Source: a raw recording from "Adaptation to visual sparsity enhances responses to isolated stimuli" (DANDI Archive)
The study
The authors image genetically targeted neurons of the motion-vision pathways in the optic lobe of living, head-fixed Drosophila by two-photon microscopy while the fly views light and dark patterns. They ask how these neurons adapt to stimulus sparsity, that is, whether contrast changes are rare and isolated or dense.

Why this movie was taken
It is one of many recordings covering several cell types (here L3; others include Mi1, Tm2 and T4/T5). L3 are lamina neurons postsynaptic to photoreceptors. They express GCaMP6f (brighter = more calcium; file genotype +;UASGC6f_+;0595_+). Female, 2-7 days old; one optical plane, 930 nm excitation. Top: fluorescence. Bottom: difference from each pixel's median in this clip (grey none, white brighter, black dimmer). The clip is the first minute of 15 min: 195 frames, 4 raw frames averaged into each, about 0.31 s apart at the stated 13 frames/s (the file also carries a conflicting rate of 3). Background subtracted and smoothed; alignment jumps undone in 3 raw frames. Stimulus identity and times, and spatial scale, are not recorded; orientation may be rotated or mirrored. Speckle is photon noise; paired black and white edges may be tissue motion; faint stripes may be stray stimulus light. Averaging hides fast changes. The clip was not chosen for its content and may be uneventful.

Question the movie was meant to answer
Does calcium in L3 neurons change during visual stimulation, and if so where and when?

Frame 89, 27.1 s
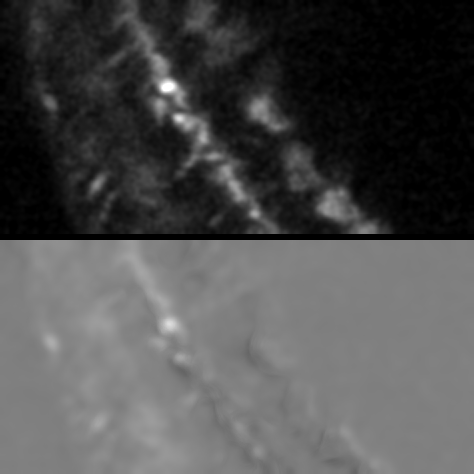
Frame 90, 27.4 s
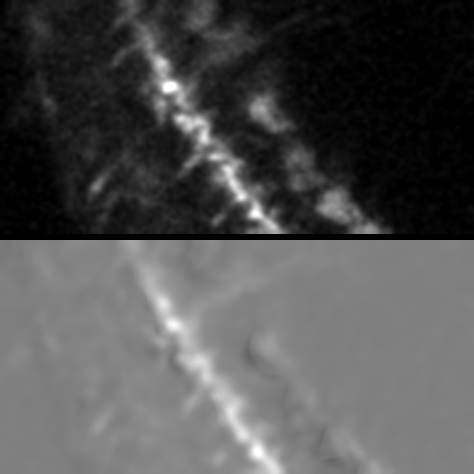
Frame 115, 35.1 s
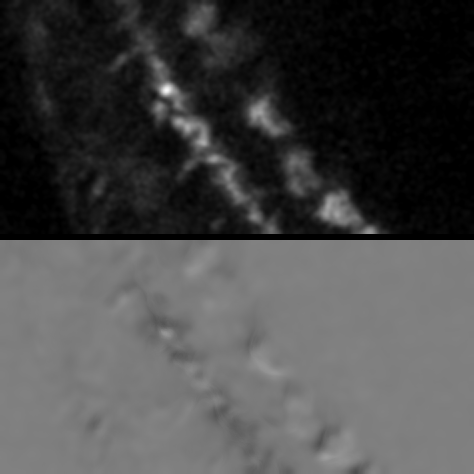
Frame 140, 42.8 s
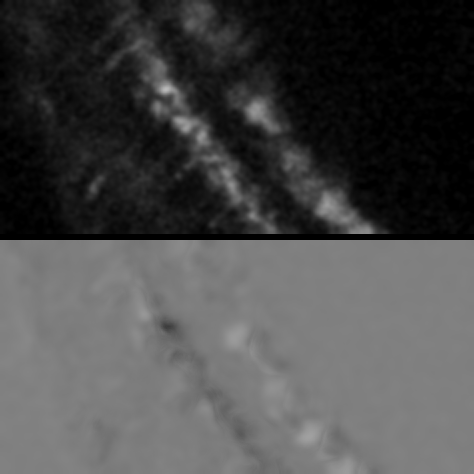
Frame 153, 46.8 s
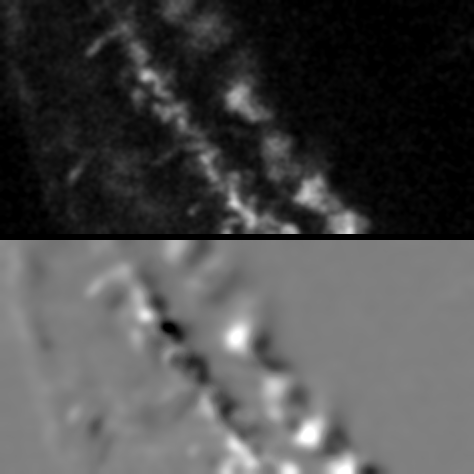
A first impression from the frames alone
Calcium runs along neighbouring columns in both directions and at apparently different speeds. The upper columns lead at 27.1-27.4 s and 56.0-56.6 s. The lower columns lead at 39.7-40.0 s and 46.8-47.7 s. At 27.1, 47.1 and 56.3 s one end of the band is above its median while the other is at or below it, which a rigid shift or common focus change would not easily produce. Crossing takes roughly 0.2 s at 27 s but about 0.4-0.45 s at 47 and 56 s. Medulla columns are known to be retinotopic, so edges or bars moving in opposite directions at different speeds are the likely cause (inference). A second L3 fly repeats the lower-to-upper order, so spontaneous waves are unlikely.

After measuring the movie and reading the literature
Moving pattern sweeps along fly visual map
In two of three flies, a row of relay terminals for light signals lit up one after another, sometimes top to bottom and sometimes bottom to top, at matching times in the two recordings, as expected if a pattern on the screen moved in different directions across the fly's map of visual space.

What could not be tested comes first: there is no stimulus log, so the moving pattern is inferred and its speed is unknown. A third L3 movie (776, from later in its recording) did not show the effect: 1 of 29 rises was ordered.

L3 neurons carry light signals into the medulla, one cell per column, and columns map visual space. The first reader saw calcium run along the row of L3 terminals in both directions. This is real. The upper end leads at 27 and 56 s (+0.32, +0.62 s along the row), the lower end at 40 and 47 s (-0.36, -0.66 s), with rank correlations of 0.95 or more in size. In a census of all 15 detected rises, exactly these four are ordered. Averaging does not explain it: 2,000 simulated simultaneous rises gave at most 0.08 s. The laser scan lasts at most 77 ms and cannot reverse. Tissue jumps near some events, but not at 27 s.

The second fly, 833, is the main test. It has six sweeps, with spans -0.39, -0.59, +0.55, +0.35, -0.38 and -0.60 s, so both directions, not only lower-to-upper as the reader wrote. All three that overlap the main movie in recording time match it in sign and span. The sequence in 833 repeats after about 39.4 s (r 0.92). Together, 10 of 10 isolated sweeps in two flies are ordered. Spontaneous waves or movement would hardly keep the same timetable in two animals.

Other results are mixed. Mi1 was active close to the same times, but its order at 38 and 46 s did not match L3. The soma row was ordered in one event, when the tissue moved, and pixels left of the band shared the order, which may be off-target or out-of-focus processes. Trace alignment between the two L3 flies peaks where expected, but at r 0.47 only.

The best explanation is a programmed pattern moving over the screen in several directions, read out by a retinotopic row. Different speeds are not needed: quick and slow pairs each contain both directions, and their onset gradients point along different image axes. One speed along four directions, projected on one strip, would suffice.

The record mentions the column map but no stimulus times; the source paper was not found. The nearest paper opened, PMC8967382, states the retinotopic map and L3 excitation at light offset. What remains new is only the hidden stimulus timetable recovered from these files.

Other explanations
(1) True speed differences between the pairs: fits the roughly 1.9-fold ratio; 25-30%; not testable without the log. (2) Averaging of four raw frames: blurs timing but simulated simultaneous rises give at most 0.08 s; cannot give both signs in the same beads; under 2%. (3) Raster scan lag: at most 77 ms at the stated 13 Hz, one sign; may shift each span by that much; excluded as the cause. If the conflicting rate of 3 were the true one, all times would scale and the order would stay. (4) Tissue motion, focus, registration: jumps near 47 and 56 s and blur near 40 s, but none at 27 s, and 833 has no shift over 5 px; under 3%. The excerpt and registration were chosen without reference to content. (5) Spontaneous waves: would not match in recording time, sign and span between flies (3 of 3) or return after 39.4 s; under 3%. (6) Stray light: dark tissue-free area changes only 1.3-3.5 raw units at the four events, up to 1.6 SD; but background was already subtracted, and the pixels left of the band share the order with similar relative amplitude, so a small contribution, or off-target or out-of-focus neurites, cannot be excluded; under 3% as the cause.

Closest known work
Nearest: PMC8967382 (opened, passages only): columns form a retinotopic map, L1-L3 depolarise at light offset, and lamina (L1) calcium to moving edges was recorded. Same: the principle and the cell class. Differs: no passage read plots onset order along an L3 row. PMC11450186 (opened, passages): OFF edges at 30 deg/s, L3 calcium data, receptive fields of single terminals; no sweep along columns in passages read. PMC8371135 (opened, passages): bar-mapped Tm9 receptive fields; other cell. PMC10673857 (opened, passages): L3 and Mi1 responses to expanding discs. Left as new: nothing in principle; only the measured order and about 39.4 s cycle in these files.

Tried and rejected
First kernel fit at 47 s hit its grid limit, redone. Soma row as control: disordered in three events (p 0.06 or more) but ordered at 56 s (rho 0.81, p 5e-4) when tissue moved. 833 frame 98 rise: span -0.87 s, p 0.003, not ordered at the threshold; opposite in sign to the sweep just before it. 776: 1 of 29 ordered (30.5 s, span 0.97 s, p 3e-4); one more at p 0.01; two with too few bins. Mi1: 27 and 55 s upper-first (R2 0.50, 0.70); 38 s weak (R2 0.16) and 46 s upper-first (R2 0.38), against the L3 order at 40 and 47 s; its first flash at 4.6 s also had a gradient (R2 0.67). Mi1 leads L3 by about 3 frames, r 0.59, suggestive only. Tm2: one ordered event at 28.0 s (R2 0.80), two others not (R2 0.16, 0.08). Last literature search was refused.

